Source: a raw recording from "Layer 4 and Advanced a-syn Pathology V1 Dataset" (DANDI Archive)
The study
Alpha-synuclein preformed fibrils, which seed Lewy-like aggregates, were injected into mouse primary visual cortex (V1). Neuronal calcium was then imaged in vivo, in layer 4 (Scnn1a-Cre:GCaMP8s mice, 3-6 months after injection) and at an advanced stage (Thy1-jRGECO1a mice, 11-13 months).

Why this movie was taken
It is one of many runs collected to follow cortical activity; nobody chose it for what it shows. It is a spontaneous activity run in live Scnn1a-Cre:GCaMP8s mouse 1101, V1, 4 months after injection; the file does not say whether this mouse got fibrils or was a control. Two-photon imaging of GCaMP8s, targeted mainly to layer 4 excitatory neurons; it brightens when they fire and does not label aggregates. Left: fluorescence, fixed contrast. Right: same field, dF/F above each pixel's 30th percentile in this clip, black 0% to white +116%; fine speckle is noise, embossed edges are tissue motion. Clip 0-59.6 s, 150 frames, each averaging 4 raw frames (10 Hz, so 0.4 s per frame), from raw frames 799-1398 of 3000. Frames rigidly aligned and smoothed, so very brief events are blurred; bleaching not corrected. Scale not recorded; orientation may be rotated or mirrored.

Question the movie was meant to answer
Which cells in the field change in calcium signal during a spontaneous run, when, how strongly, and are any changes shared between cells?

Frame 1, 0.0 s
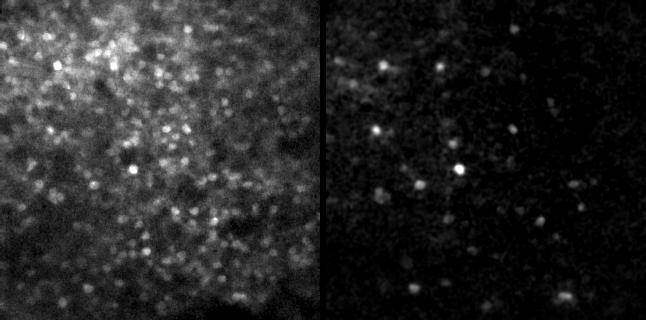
Layer 4 excitatory neurons of the visual cortex are packed here as small, round cell bodies within a haze of their own dendrites and axons; the dark gaps are probably blood vessels or unlabelled tissue. These cells normally receive thalamic input and pass it on, largely to layer 2/3, while exciting one another and being held in check by local inhibitory neurons, which this Cre line should leave mostly unlabelled. When a cell fires, calcium enters through voltage-gated channels and binds GCaMP8s, which brightens within tens of milliseconds and dims over a few hundred milliseconds or more, so a glow lasting seconds would imply repeated firing. With no stimulus imposed, the run asks which cells become active and whether they do so together; whether this mouse carries α-synuclein pathology is not stated.

At the start, the network is sparsely active. Many cell bodies show resting fluorescence, but only about a dozen stand clearly above their own baseline. One cell near the centre of the field reaches the top of the dF/F scale, at least about 116%, and a few others are strongly raised. They lie scattered among quiet neighbours, with little rise in the surrounding neuropil, which argues against a population-wide burst at this instant. One frame cannot show whether these cells began firing together.

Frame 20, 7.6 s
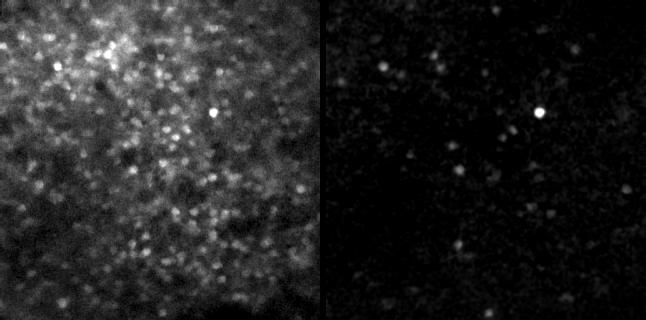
Layer 4 activity passes from one set of cells to another rather than rising as a single population burst. The central neuron stays at or near the top of the scale until about 6.4 s, with shallow dips, then halves to a modest glow by 7.6 s. Because more than 6 s far outlasts the decay of a single GCaMP8s transient, it was probably firing repeatedly and then slowed. A neuron to its left is already fading by 2.4 s and is low by 5.2 s. A cell right of centre shows no clear rise at 6.4 s but is near the top of the scale by 7.2 s, probably from a burst of spikes, while its neighbours stay quiet.

Not every course is separate. Between 4.8 and 6.0 s the central neuron and two upper-left cells brighten again, one from about 33% to 103%, and all three decline after 6.4-6.8 s. A shared drive is plausible, since these rises mostly exceed the weak neuropil lift of about 10%. However, the tissue moves at 5.2-6.4 s, so some of this re-brightening, and the lift itself, may be motion.

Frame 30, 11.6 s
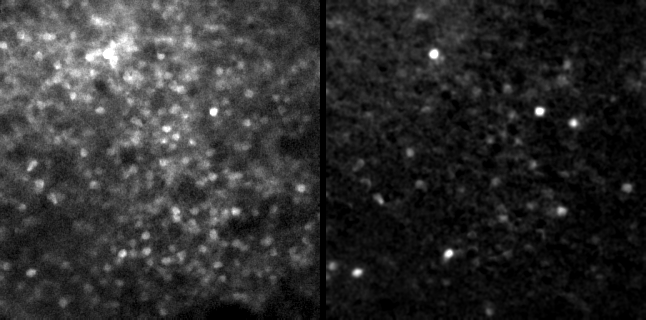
Layer 4 goes through a brief lull and then recruits a new, scattered set of neurons in two steps. By 8.4 s the original central neuron and the others active earlier are fading, while the cell right of centre stays near the top of the scale through 11.6 s. Holding that level for about 4 s probably takes continued spiking, since a single burst should have decayed.

The first step comes at 8.8-9.2 s. A cell in the densely labelled upper region, one low in the field, one at the right edge and fainter cells elsewhere brighten together, by about 35-80% against a neuropil lift of about 10% and with hardly any image shift. Near-coincident onsets so far apart suggest a brief common input, thalamic or recurrent, although chance is possible. The upper cell then dips and saturates only by 11.6 s, whereas the low one is strong by 10.4 s and holds.

The second step comes at 11.2-11.6 s, when a cell at lower left and a neighbour of the sustained cell rise sharply, the neighbour having been quiet at 10.8 s. Sharing at onset is therefore partial, and each cell then keeps its own course.

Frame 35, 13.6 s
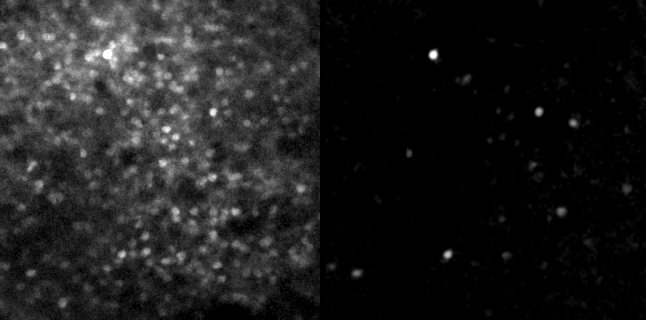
The layer 4 cells recruited by 11.6 s are now mostly quietening, with little new recruitment. The long-active cell right of centre and its late-bursting neighbour dim mainly by 12.4 s and then hold a moderate glow. Calcium is probably being cleared as their firing slows, with some spikes continuing. The two strong cells low in the field also weaken, the left one more. The neuron in the densely labelled upper region stays saturated throughout, so it is probably still firing, although clipping hides any change above the limit.

A fainter cell left of centre peaks around 12.4-12.8 s while others fade, then declines, again suggesting partly separate drive. A small patch beside the upper neuron, perhaps one or two cells, brightens weakly at 13.2 s and persists.

Neuropil signal flickers up at 12.8 s and drops across most of the field by 13.6 s. Reduced shared input could do this, but so could a slight focus shift, which would also exaggerate the last dimming of weak cells.

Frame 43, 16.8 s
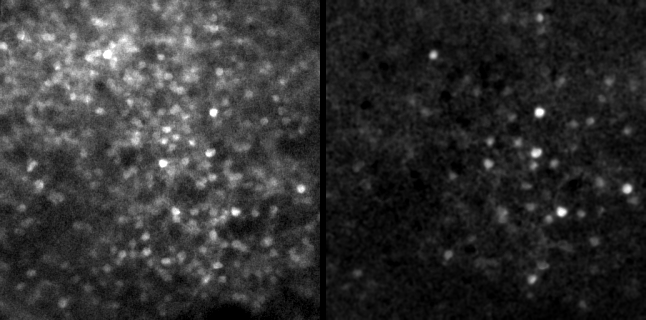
Layer 4 now shows its clearest shared recruitment so far. Between 14.4 and 15.2 s, a cell near the centre and one below the long-active neuron brighten from near zero to about 90%, the long-active neuron itself doubles back to the top of the scale, and fainter neighbours rise with them. The near-coincident onsets suggest a common input, thalamic or local recurrent excitation, although 0.4 s frames cannot show synchronous spiking. Most of these cells stay raised at 15.6-16.4 s, so a brief movement cannot explain them.

Recruitment is still partial and staggered. The central cell fades from its 15.2 s peak, while the cell below the long-active neuron holds its signal, probably through continued firing. Near the right edge, one cell climbs gradually to 16.8 s as its neighbour peaks early and weakens. A lower-right cell already moderately active since about 11 s jumps only at 16.4 s. The densely labelled region's saturated neuron finally dims after 15.2 s, arguing against uniform drive.

The neuropil brightens by about 10% at 16.8 s with no measurable sideways image shift. Real shared input is therefore possible, but a focus change is not excluded.

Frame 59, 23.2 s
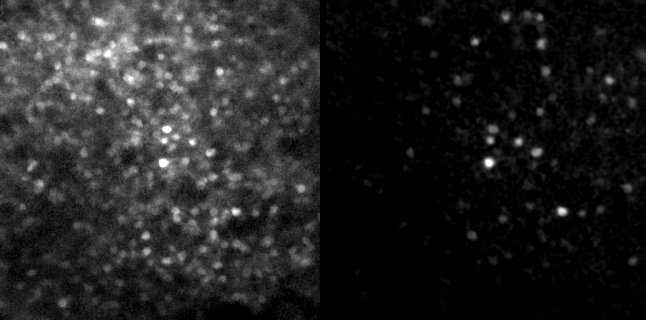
Layer 4 becomes busier and its activity moves to a different set of neurons, as the group recruited at 14.8-15.2 s breaks up. From 16.8 to 21.6 s about 30 cells stand more than 20% above their surroundings, roughly twice as many as at 13-15 s. Two neighbours near the centre overlap in sequence: the upper one surges between 18.0 and 18.4 s, stays near the top until about 21 s and then fades, while the one below it is strong by 20.0 s and still bright at 23.2 s. A lag of over a second is far too long for a single synaptic relay, so each probably has its own firing burst, perhaps within a shared excitable state. A distant upper neuron rises with the upper central cell at 18.4-18.8 s, but only briefly.

The bright neuron above right of centre dims after 20.4 s, and the right-edge cell fades from 18.0 s. The strong lower-right neuron persists, probably through continued spiking. Between 20.4 and 21.6 s scattered upper and upper-right cells switch on in quick succession, some fading soon after.

Neuropil brightens broadly at 21.2 s, with an image shift, and has dropped by 22.0 s, so shared input is possible but unproven.

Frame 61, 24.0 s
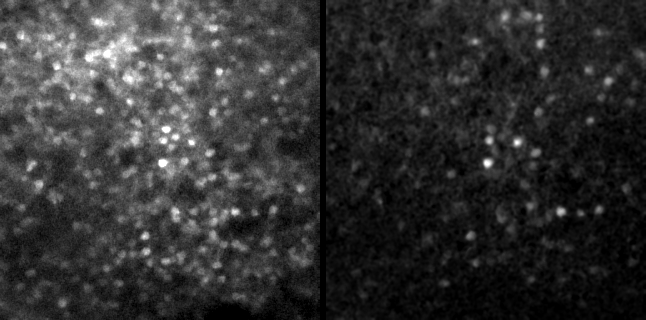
Layer 4 shows a weak, field-wide calcium rise at 24.0 s on top of continuing cell-specific activity. The neuropil, still low at 23.6 s, lifts almost everywhere by about 12%, as a shared volley into the dendrites and axons would produce. No measurable sideways image shift accompanies it, so lateral movement is a poor explanation, although a focus change could still mimic it.

The individual cells do not simply follow this rise. The bright cell near the centre stays near the top of the scale, probably still firing, and its neighbour up and to the right strengthens from about 56% to 82%, twice the background's gain. The upper neuron of the central pair and the next cell to the right change only about as much as the background, so they give no sign of new firing. The persistent lower-right neuron has fallen from 87% to about 66% since 23.2 s despite the brighter background, suggesting that its firing is slowing. Two cells beside it brighten slightly, but little more than their surroundings. Shared drive, if present, is thus weak and unevenly expressed.

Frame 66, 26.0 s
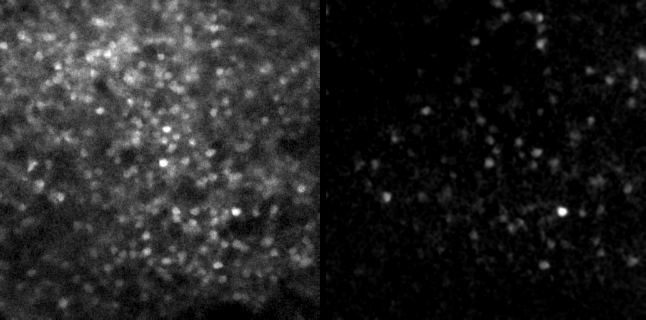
Layer 4's field-wide calcium rise is sustained from 24.0 to 25.2 s and then falls sharply by 26.0 s. It begins without an image shift and lasts over a second, making a brief episode of shared input more plausible, though motion texture at 25.2 s and a possible focus change leave it unproven. Many cells take part weakly: about 30 still stand more than 20% above their surroundings at 26.4 s, after the background has dropped.

Individual neurons keep their own timing. The bright central cell holds until 24.8 s and then dims steeply, as does its upper-right neighbour, so both have probably slowed or stopped firing. A cell near the right edge jumps at 24.4 s and declines, whereas an upper cell peaks at 24.8 s. A cell left of centre climbs to about 25.6 s, and another at lower left appears at 24.8 s and persists.

The long-active lower-right neuron strengthens again from 24.8 s and is near the top of the scale at 26.0 s as the background collapses, which points to renewed spiking of its own.

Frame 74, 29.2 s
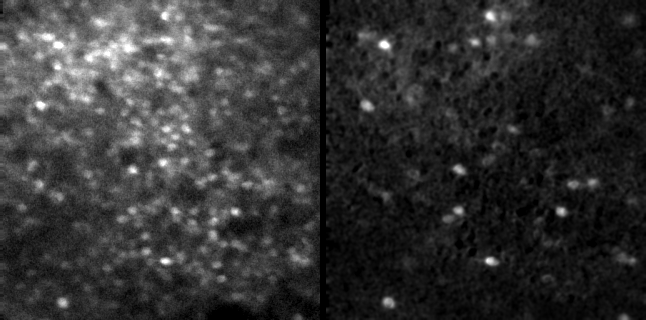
Layer 4 hands its activity to a new, widely scattered set of neurons. The many weakly raised cells at 26.0 s mostly fade by 28.0 s, while the lower-right neuron stays strong, probably still spiking, and dims from 28.4 s. A cell just below and to its left jumps at 27.2 s and then decays.

Recruitment then gathers pace. A cell near the bottom left emerges at 27.6 s and strengthens. By 28.0 s the central neuron that dominated the start of the clip switches on again, after about 18 s near baseline; both hold their signal. Between 28.4 and 28.8 s about five distant cells rise together, at the left side, upper left, top, near the centre and low in the field, and three of them strengthen further at 29.2 s. Such clustered onsets suggest a partly shared drive, thalamic or recurrent, with each cell then following its own course.

Tissue movement begins at 28.8 s and smears the image at 29.2 s, so the neuropil lift is poor evidence for a network volley and the exact rises are less certain. At 28.8 s many cells rise and none drops sharply, however, which argues against simple movement as the whole cause.

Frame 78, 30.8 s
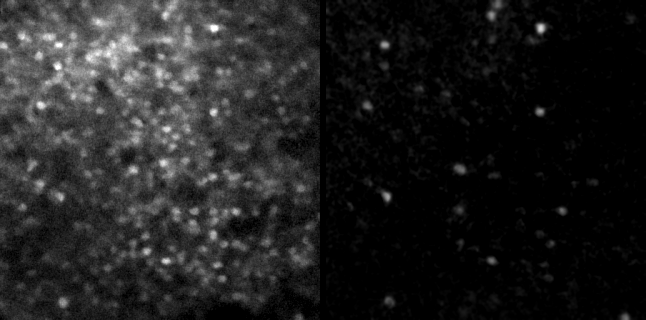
Layer 4's scattered group from 28.8-29.2 s is now winding down, while two more distant neurons fire almost together. Both lie in the upper part of the field, right of centre, one well above the other; neither stands out at 29.6 s, yet both are near the top of the scale at 30.0 s. Both have fired before: the lower is the neuron that stayed active from about 7 to 21 s, and the upper is the one that surged briefly at 18.8 s. The lower one fades clearly by 30.8 s, as after a short burst, whereas the upper stays bright, probably with more spikes. Their shared onset within 0.4 s, with no measurable image shift, fits a common input, but one coincidence could be chance.

A left-side neuron follows, rising at 30.0 s and peaking around 30.4 s. Meanwhile the upper-left, low-centre and bottom-left recruits decay, though the reactivated central neuron keeps a moderate signal.

The neuropil stays raised at 30.0 s with little motion texture, so some real population input is plausible. It then falls, first on the right, and is nearly gone by 30.8 s; waning input or a focus change could explain this.

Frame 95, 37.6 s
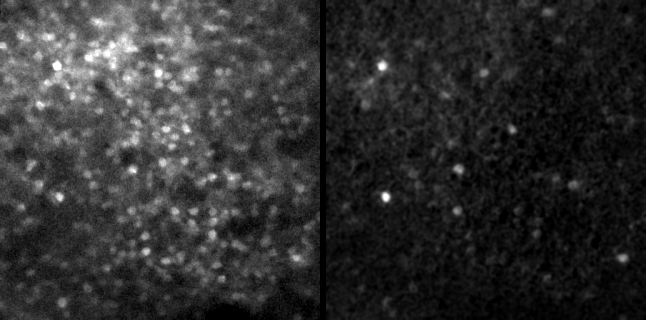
Layer 4 falls into a brief lull, with only a few cells raised at 32.4 s, then restarts through small groups that switch on together. Both cells of the upper near-synchronous pair are low by 32.4 s, so their firing has stopped or become very sparse.

Between 32.8 and 33.6 s a lower-right neuron jumps from 7% to about 94%, the central neuron from the start of the clip climbs again to 76%, and an upper-left cell active early in the clip rises to about 50%. Their near-coincident onsets suggest a common input, although a neuropil lift occurs then too. The lower-right cell declines slowly from that peak. The central neuron dips and makes a second rise to about 96% at 35.6 s, just as the upper-left cell leaps to 112%. The left-side neuron follows more gradually, from 35 s to near saturation by 37.2 s. These later offsets show that recruitment is shared at some onsets but not sustained in step. The upper-left cell's neighbour, active at 30.8 s, rises only weakly, so adjacent cells are recruited separately.

Neuropil flickers up at 33.2, 35.2-35.6 and 37.2-37.6 s but is dark at 36.4 s, when the left-side and upper-left cells are bright, so a field-wide artefact cannot explain them.

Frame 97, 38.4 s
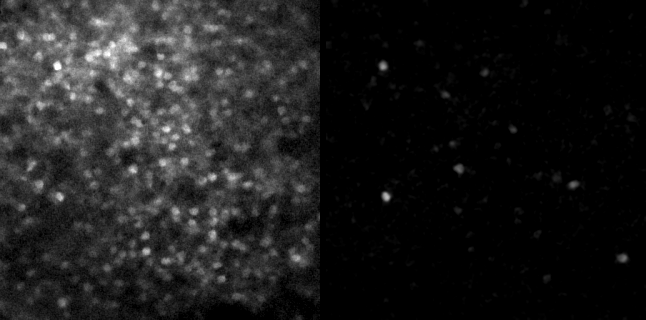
Layer 4 is quietening again, and the two bright left-sided neurons now wane together. Between 37.6 and 38.4 s the upper-left cell falls from about 99% to 49% and the left-side cell from about 101% to 60%, so firing has probably slowed or stopped in both. The left-side cell starts and ends slightly higher, perhaps because its burst was stronger or lasted longer, although clipping could hide an earlier decline. Their parallel fall is compatible with a shared loss of drive, but also with simple calcium clearance after separate bursts.

The central neuron and the lower-right edge cell each lose about 40% of their signal, and the cell below the central one nearly disappears. A neuron right of centre instead keeps almost all of the modest signal it gained at 37.6 s, so it is probably still spiking.

Neuropil falls in two steps and is almost dark by 38.4 s. Waning population input or a focus shift could cause this, and either would deepen the apparent fading of weak cells. The right-of-centre cell's steadiness against that fall is more likely its own activity.

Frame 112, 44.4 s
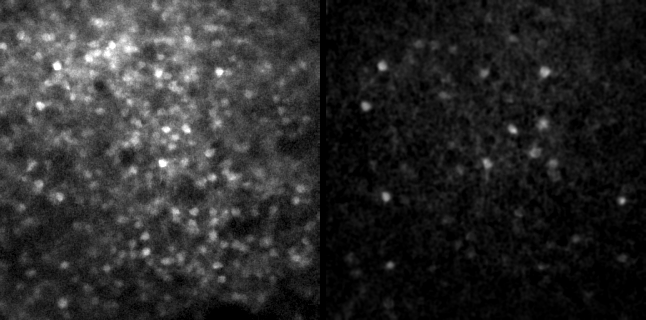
Layer 4 moves from staggered firing in a few left-sided neurons to a sharper shared recruitment at 44.4 s. The left-side cell brightens again at 39.2 s, dips, then recovers by 42.0 s, suggesting separate bouts of spiking rather than one long decay. A lower-left neuron is strong by 40.4 s and fades after 41.6 s. One near the left edge peaks around 42.4 s, and the upper-left cell returns by 43.2 s, when a right-edge neuron also appears. Such spacing looks like independent bursts.

At 44.4 s, by contrast, four or five cells rise within a single 0.4 s frame, from near zero at 44.0 s to about 50-60%: one in the centre, one at upper right of centre and others between them. The central one and the cell to its right also rose together at about 15 s, which makes a recurring shared input plausible. A nearby neuron had been strengthening since about 42 s, and the central neuron from the start of the clip stays low, so recruitment is selective.

Neuropil lifts field-wide at the same moment, with a slight image shift. Common thalamic or recurrent input could drive both, but movement or a focus change may contribute.

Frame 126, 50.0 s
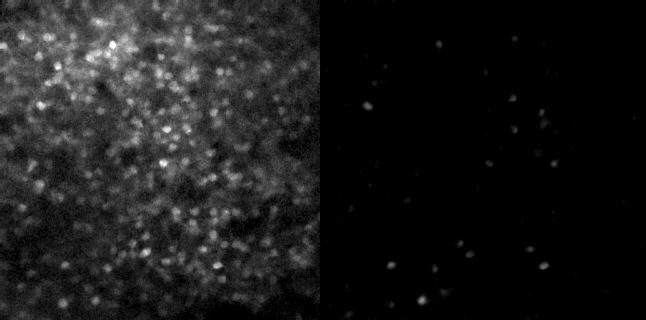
Layer 4's shared recruitment at 44.4 s breaks up quickly, and a far more widespread, abrupt one follows at 49.2 s. By 45.2 s the cells recruited at 44.4 s have lost about half or more of their rise, so their firing was probably brief. A right-edge neuron peaks at 46.0 s as a cell in the densely labelled upper region switches on. By 47.2-48.0 s two central neurons glow moderately and the lower-left cell returns strongly, while neuropil is low, which looks more like local or selective input than a field-wide volley.

Between 48.8 and 49.2 s more than ten cells brighten within one 0.4 s frame, many from near zero to 45-85%. They include the left-edge neuron, one above centre, the long-active cell right of centre, and several low in the field. This is the most synchronous recruitment so far, with more coincident onsets than chance overlap of the cells' rises would give, so shared thalamic or recurrent input is likely.

Neuropil surges and the image shifts at the same frame, so movement may add to the rises. However, no cell drops sharply at 49.2 s, and the recruits decay over about a second, as calcium would, with many still visible at 50.0 s although the neuropil lift has gone.

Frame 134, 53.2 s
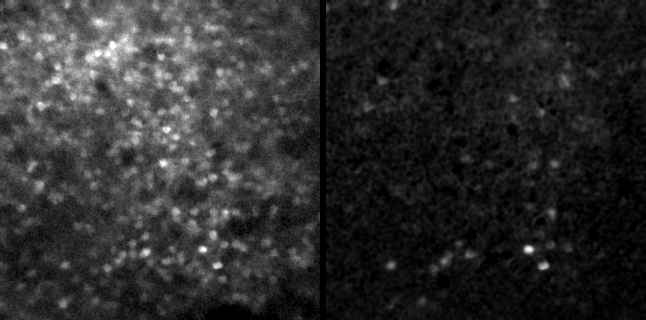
Layer 4 lets the widespread group from 49.2 s subside, then recruits a smaller set low in the field. The lowest bright cell from that group holds until about 51.6 s and has roughly halved by 53.2 s, and the left-edge neuron fades earlier, so firing has probably slowed or stopped in both. A neuron low and left of centre, in a loose row of weakly active cells, is bright by 51.2 s, peaks around 51.6 s and declines by 52.8 s, as after a short burst.

A second low-field neuron, farther right, stays weak until 51.2 s, then climbs from about 16% to 93% by 52.4 s and holds, probably through sustained spiking. Its close neighbour rises over the same 51.2-52.0 s, from about 25% to 61%, as does another cell in the row. They had also brightened together at 49.2 s, so some common drive is likely, although the second neuron alone goes on to near saturation.

Neuropil lifts at 51.6 s, when the image shifts, and again at 53.2 s, with little shift. Movement may therefore contribute to the first lift but hardly to the second. The second neuron's climb while the neuropil falls at 52.4 s makes its firing more secure.

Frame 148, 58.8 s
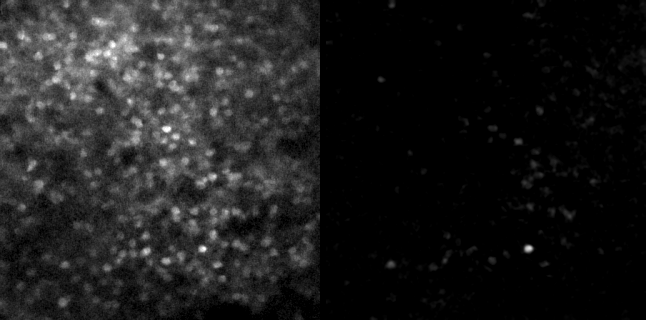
Layer 4 drops into another sparse phase, with one low-field neuron outlasting nearly all the others. That neuron stays at or near the top of the dF/F scale from 53.2 to 58.4 s, far longer than a single GCaMP8s transient, so it is probably still spiking; by 58.8 s it has dropped to about 70%. Its close neighbour holds about 50-60% until 54.4 s and is weak from 55.2 s, which shows that the two no longer share the same drive. The loose row to their left glows until about 55.2 s, and one of its cells persists to 56.0 s.

Few cells join. An upper-left neuron, barely raised at 55.2 s, peaks near 77% at 56.4 s and declines by 57.6 s, as after a short burst, and a cell low near the centre jumps in the same frame. A cell right of centre brightens at 55.6-56.0 s, dips, and returns to a similar level at 58.0 s, so it follows a different course.

Neuropil lifts at 55.6-56.0 s with an image shift and motion texture and is gone by 56.4 s, making movement a good explanation. The upper-left neuron is brightest after that lift ends, so its activity is more secure.

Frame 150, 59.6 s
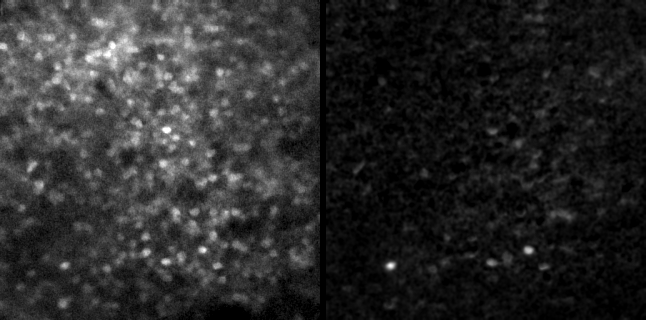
Layer 4 ends the clip by handing its strongest activity to a different neuron. A lower-left cell, weakly raised at 58.8 s, brightens sharply from about 25% to 77% by 59.2 s and is strong at 59.6 s, probably from a burst of spikes. It is the same cell that was strong at about 40-41 s and again at 48 s, so it fires in separate bouts. The long-active low-field neuron, which had already dropped by 58.8 s, dims only slightly further, so its firing is probably slowing, while a cell to its left strengthens modestly. These different courses argue against one drive acting equally on all three.

Neuropil lifts across the field from 59.2 s, and an image shift and embossed texture follow at 59.6 s, so movement or a focus change may explain part of it and blur the weak right-of-centre cells. The lower-left neuron's rise is far larger and confined to its cell body, making real firing more secure.

Across the minute, activity has mostly passed among small, changing sets of cells, with occasional partial co-recruitment. Nothing here shows whether α-synuclein pathology shapes that pattern.

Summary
Layer 4 excitatory neurons normally receive thalamic input, excite one another and are restrained by local inhibition. Calcium entering during spikes brightens GCaMP8s, so second-long glows probably mean repeated firing.

Here activity passed among small, changing sets of scattered cells. About a dozen were raised at 0.0 s, led by a central neuron that stayed strong until about 6.4 s and returned at 28 and 33.6-35.6 s. New cells came on in steps at 8.8-9.2 and 11.2-11.6 s, and a shared group at 14.4-15.2 s. From 16.8 to 26 s the field was busiest, with about 30 cells raised, then it became sparse. Other groups formed at 28.8, 33.2-33.6 and 44.4 s. The most synchronous came at 49.2 s, when more than ten cells brightened in one frame and decayed over about a second. From 53 to 58.4 s one low-field neuron outlasted nearly all the others; a lower-left cell brightened sharply at 59.2 s. Neuropil rose repeatedly, sometimes with movement, and a field-wide volley was never established.

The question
The movie answers this partly. It shows well which neurons change and when, to within about 0.4 s. The strongest, including the central cell at 0-6.4 s, the cell right of centre from 7.2 to about 21 s and the low-field neuron at 53.2-58.4 s, reach about 116% dF/F or more, where clipping hides their true size.

Some changes are shared, but among subsets: best at 49.2 s, where coincident onsets exceed chance, and more tentatively at 8.8-9.2, 14.4-15.2, 28.8, 30.0 and 44.4 s. Movement coincided at 49.2 s, but no cell dropped sharply then. Cells usually separate afterwards. Shared input is therefore likely at times, but spike synchrony and its source remain unresolved. No disease effect can be judged.

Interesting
1. The same neurons return with different partners. The central cell fires at 0-6, 28 and 33-36 s, and the cell right of centre at 7-21, 30.0 and 49.2 s, among mostly different companions. In layer 2/3 of mouse V1 some ensembles are stable and others transient (PMC8376248); flexible ensembles or independent firing could explain this. I am confident of the recurrence, unsure of its cause. Test: extract traces from the full run and compare co-activity with time-shuffled data.

2. Some cells stay bright for 5 s or more while close neighbours fade. This probably reflects sustained spiking; slow calcium clearance, perhaps from altered cell health, is less likely but possible. Test: targeted electrical recording during imaging, then comparison of fibril and control mice.

3. Neuropil lifts of roughly 5-13% recur every few seconds, yet sideways image shifts are hardly commoner during them than at other times (about a third against a quarter of frames). Lateral movement therefore does not explain most of them, but the image is less sharp when brighter, so focus change or arousal might. My confidence is low. Test: record running and pupil size, with a calcium-independent reference fluorophore.

